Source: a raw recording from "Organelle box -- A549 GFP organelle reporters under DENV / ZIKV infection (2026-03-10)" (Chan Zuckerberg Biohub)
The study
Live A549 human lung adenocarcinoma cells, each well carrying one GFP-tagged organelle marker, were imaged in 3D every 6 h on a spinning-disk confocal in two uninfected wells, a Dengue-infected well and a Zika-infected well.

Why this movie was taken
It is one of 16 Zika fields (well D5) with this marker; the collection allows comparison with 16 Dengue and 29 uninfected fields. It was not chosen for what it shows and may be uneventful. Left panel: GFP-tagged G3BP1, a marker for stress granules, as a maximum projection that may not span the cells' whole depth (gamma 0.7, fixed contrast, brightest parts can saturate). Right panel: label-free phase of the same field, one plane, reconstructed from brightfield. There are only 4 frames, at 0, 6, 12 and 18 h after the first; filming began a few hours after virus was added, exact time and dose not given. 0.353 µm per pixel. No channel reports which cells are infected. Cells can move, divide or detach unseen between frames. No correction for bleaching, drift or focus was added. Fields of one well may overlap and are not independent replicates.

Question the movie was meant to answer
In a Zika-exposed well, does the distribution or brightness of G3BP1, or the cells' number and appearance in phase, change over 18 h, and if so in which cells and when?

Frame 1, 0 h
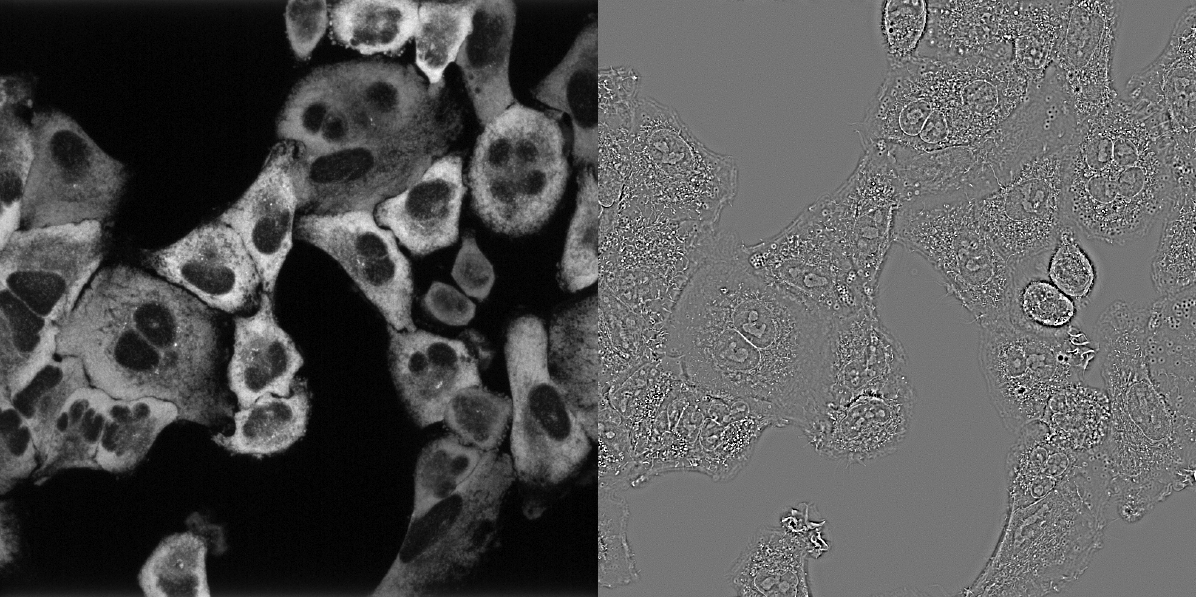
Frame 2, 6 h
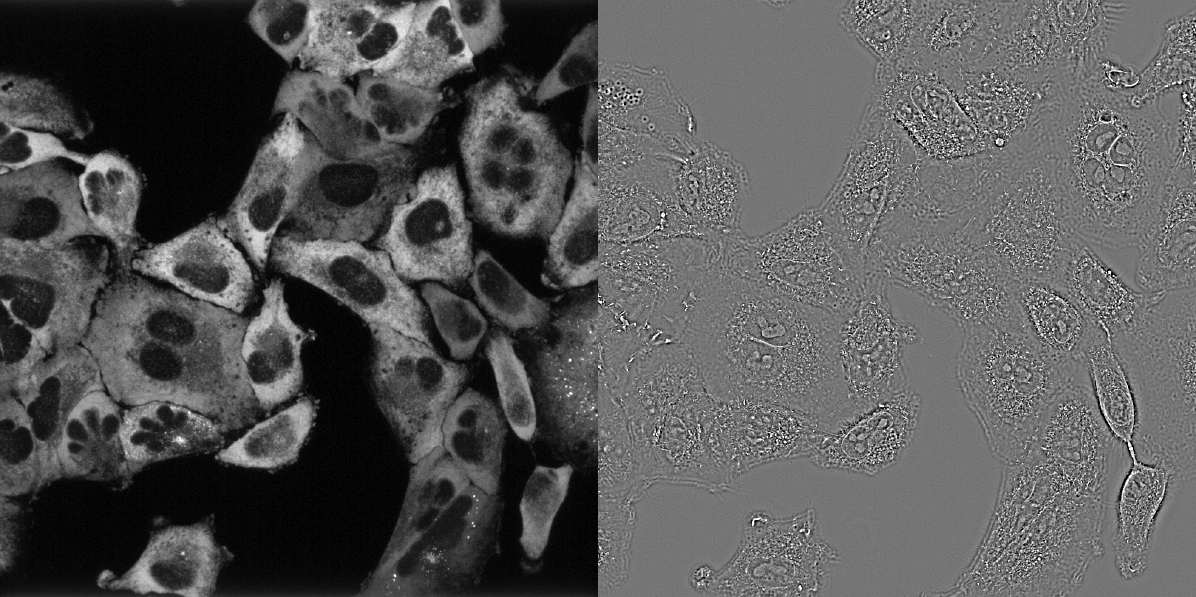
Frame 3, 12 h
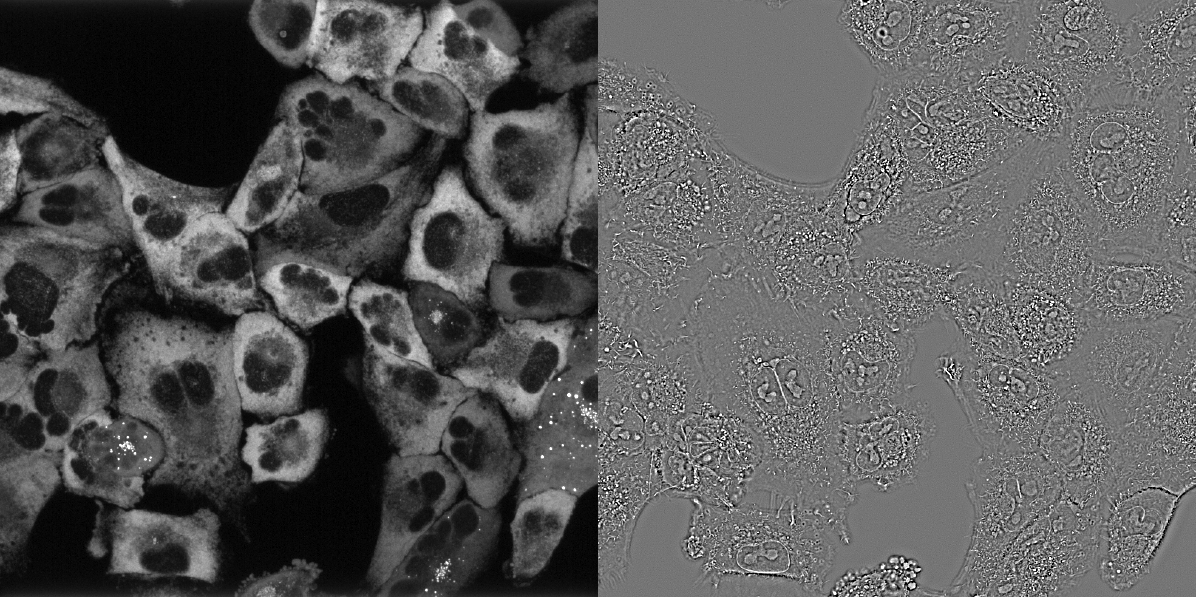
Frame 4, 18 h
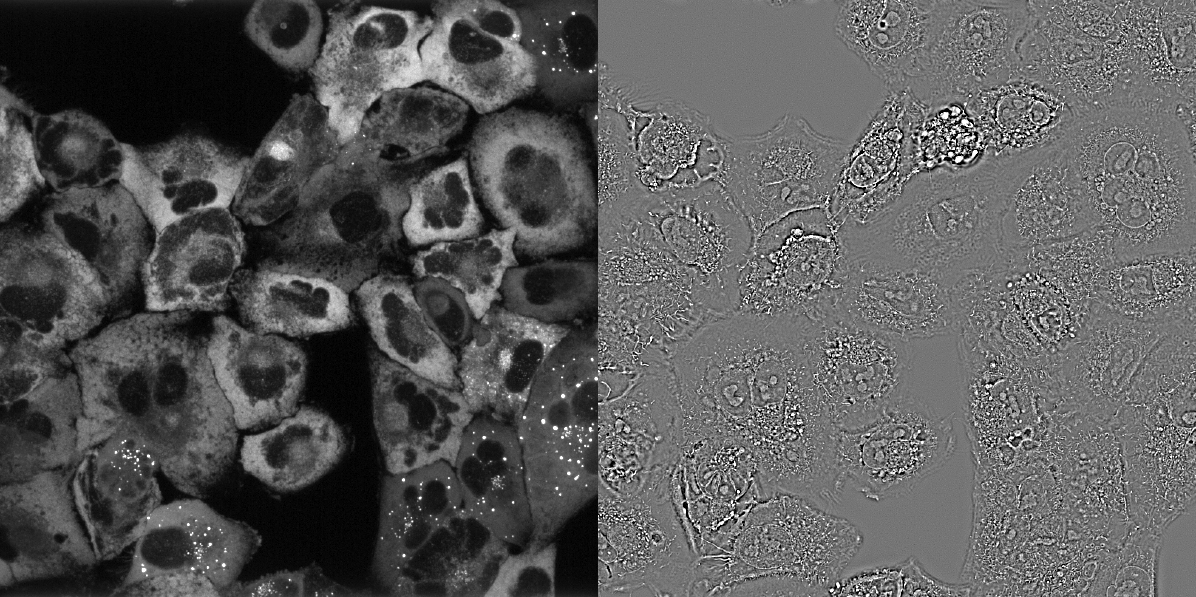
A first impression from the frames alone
G3BP1 gathers into one large compact juxtanuclear mass while the surrounding cytoplasm dims. Seen: a bright juxtanuclear patch is already hinted at 6 h in the cell at this place, is distinct at 12 h, and is a compact mass of about 7 by 6 µm at 18 h, when the surrounding cytoplasm is much dimmer. The cell has no scatter of small puncta. Known: stress granules and RNase L-dependent bodies are normally multiple and smaller. Inference: G3BP1 is being drawn into a single depot, perhaps an aggresome, a viral replication compartment or a site where viral proteins or RNA hold G3BP1. Sequestration would also disarm granule assembly, which would explain the absence of puncta. Cell rounding or overlap in the maximum projection could brighten a patch, but would not easily dim the rest of the cytoplasm.

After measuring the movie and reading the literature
One Zika-exposed cell gathers G3BP1 beside its nucleus
In a Zika-exposed well, one lung cell held a single 7 by 6 µm mass of a stress-granule protein beside its nucleus at 18 hours; one Dengue field had several comparable but grainier masses, two other Zika fields had only weak ones, and none was seen in two uninfected fields.

No viral marker, ER marker or z-stack exists here, so what the mass is, and whether its cell is infected, cannot be tested. What follows separates what is seen from what is inferred.

SEEN. G3BP1 is normally spread through the cytoplasm and condenses into many small granules when translation stalls. In one slender cell of the Zika well, a single smooth mass of 7.2 x 5.9 µm lay against the nucleus at 18 h, at 5.4 times its surroundings and unclipped. A weaker patch (2.4 times) lay there at 12 h. In phase, the mass overlies a round granular zone beside the nucleus. The 6 h "hint" is a bright cell tip about 25 µm away from the nucleus.

The cell did dim: a cytoplasmic spot fell from 0.56 to 0.10 between 12 and 18 h while one bright neighbour held at 0.52-0.51. But the mass's excess is only about 15% of the projected cell signal, and the total halved between 6 and 12 h, before the mass was bright. The outlined area then grew from 465 to 779 µm2. Sequestration is therefore not the main cause of the dimming.

REPEATS. Comparably strong masses appear in 1 of 5 other movies, the Dengue field, with 8 detector hits of 1.7 or more at 12-18 h against none in two uninfected fields. They are grainier. Both other Zika fields show weak smooth depots by eye, but none scores above the highest uninfected hit (1.89, a bright corner at 6 h). The focal cell's own 12 h patch (1.46) is also inside the control range. Of 9 Zika hits of 1.7 or more, 2 are smooth depots, 5 are granule clusters and 2 were not examined. Fields within a well are not independent, so this is an association only.

PROJECTION. A maximum projection of a contracting, vacuolated cell could produce the weak patches and some of the dimming. It would less easily produce a sharp fivefold mass.

INFERRED. The best reading, about 0.5, is G3BP1 held in or around the juxtanuclear replication zone. The nearest paper opened reports G3BP1 colocalised with dsRNA in fixed Zika-infected Huh7 cells (PMC6613768). Zika replication vesicles cluster beside the nucleus in A549 (PMC13288479), and ER converges there in live cells (PMC10754076), though in compartments larger than this mass. Against it, G3BP1 did not enrich in Zika replication organelles in A549 (PMC10830107). A virus-independent protein depot or a thickness effect remain open.

What is left as new is small: one timed live example in A549 and a Dengue field with grainier masses. Z-stacks, dsRNA and vimentin staining, and a blind count over all fields would decide.

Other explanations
1. Aggresome or protein depot in a stressed cell, without viral RNA holding G3BP1 (about 0.2). For: contracted, vacuolated look at 18 h; aggresomes are published for Zika in A549 (PMC13288479). Against: Dengue masses also occur in cells without that look (by eye). It overlaps with the main explanation, since that paper finds the replication vesicles inside the aggresome-like structure. Test: ubiquitin, p62 and vimentin stains; not possible here.
2. Thickness or projection effect: G3BP1-rich cytoplasm piled up centrally while the rest thins or is displaced by vacuoles (about 0.2). A maximum projection could produce much of the weak 12 h patch and the weak Zika depots, and the dimming may be partly thinning. Against it as the sole cause: 5.4x contrast and a sharp edge at 18 h. A maximum projection does not sum depth, but a taller cell can still look brighter if the stack cuts through it better. Test: z-stack; not available.
3. Fusion or clustering of ordinary stress granules (about 0.06 for the focal cell, more plausible in Dengue, where masses are grainy). The focal mass is smooth with no puncta at 12 h, but a 6 h gap could hide them.
4. Overlying debris or neighbour (about 0.04). A dying vesicular cell lies about 70 px away at 18 h. The single phase plane cannot fully exclude overlap.
5. Display, bleaching, saturation: unlikely as the main cause. Contrast is fixed, the mass is not clipped, and one bright neighbour held its level.

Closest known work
NEAREST, PMC6613768 (passages read): in Zika-infected Huh7 cells fixed at 1 day, G3BP1 goes from diffuse to strongly colocalised with dsRNA and co-isolates with replication complexes. Same: redistribution of G3BP1 in infection, and proposed sequestration. Differs: fixed Huh7, antibodies, viral markers present, no time course. Left as new: only a timed live example of one large depot in A549, plus a Dengue comparison from one field.
PMC13288479 (passages read): in A549, Zika replication vesicles cluster on one side of the nucleus at the centrosome (about 80% of cells at 24 h) in a vimentin-caged aggresome. Same: cell line, place, rough timing. Differs: in the passages read, G3BP1 is used only to show stress granules in West Nile infection.
PMC10754076 (passages read): live imaging of Zika ER clusters converging into one perinuclear compartment from 16 h, with perinuclear compartments in Dengue too. Differs: ER marker in HeLa; main compartments are 50-300 µm2, against 33 µm2 here, so the mass falls below that paper's size class.
PMC10830107 (passages read): in A549, G3BP1 did not enrich in Zika replication organelles at 24 h. This conflicts with the explanation.
PMC5531678 (passages read): Zika draws TIAR to perinuclear replication foci. Its discussion cites Japanese encephalitis virus capsid sequestering G3BP1 and USP10 in the perinuclear region.
PMC13517270 (passages read): the Zika compartment is a toroid or sphere beside the nucleus. No G3BP1 passage was returned.
PMC11962251 (review, passages read): lists sequestration of stress-granule proteins into viral replication sites as a known strategy.
PMC5533921 (Zika and stress-granule proteins): not in the open collection, not opened.

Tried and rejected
The 6 h "precursor" was rejected: it lies at the cell tip. Transfer into the mass as the main cause of dimming was rejected: the excess is 15% of the total, and the total halved between 6 and 12 h when the mass was small. The idea that a depot explains the absence of puncta was not supported: some Dengue cells show a bright mass and puncta together. Two simpler blob detectors were unspecific. The one in a check still accepted bright corners, including uninfected ones at up to 1.75. The strictest finds the 18 h mass but also accepts clusters of small granules and one uninfected corner (1.89), and does not separate the 12 h patch or most weak Zika depots from controls. Not run: blind cell-by-cell scoring, and the four unopened movies (five-movie limit).

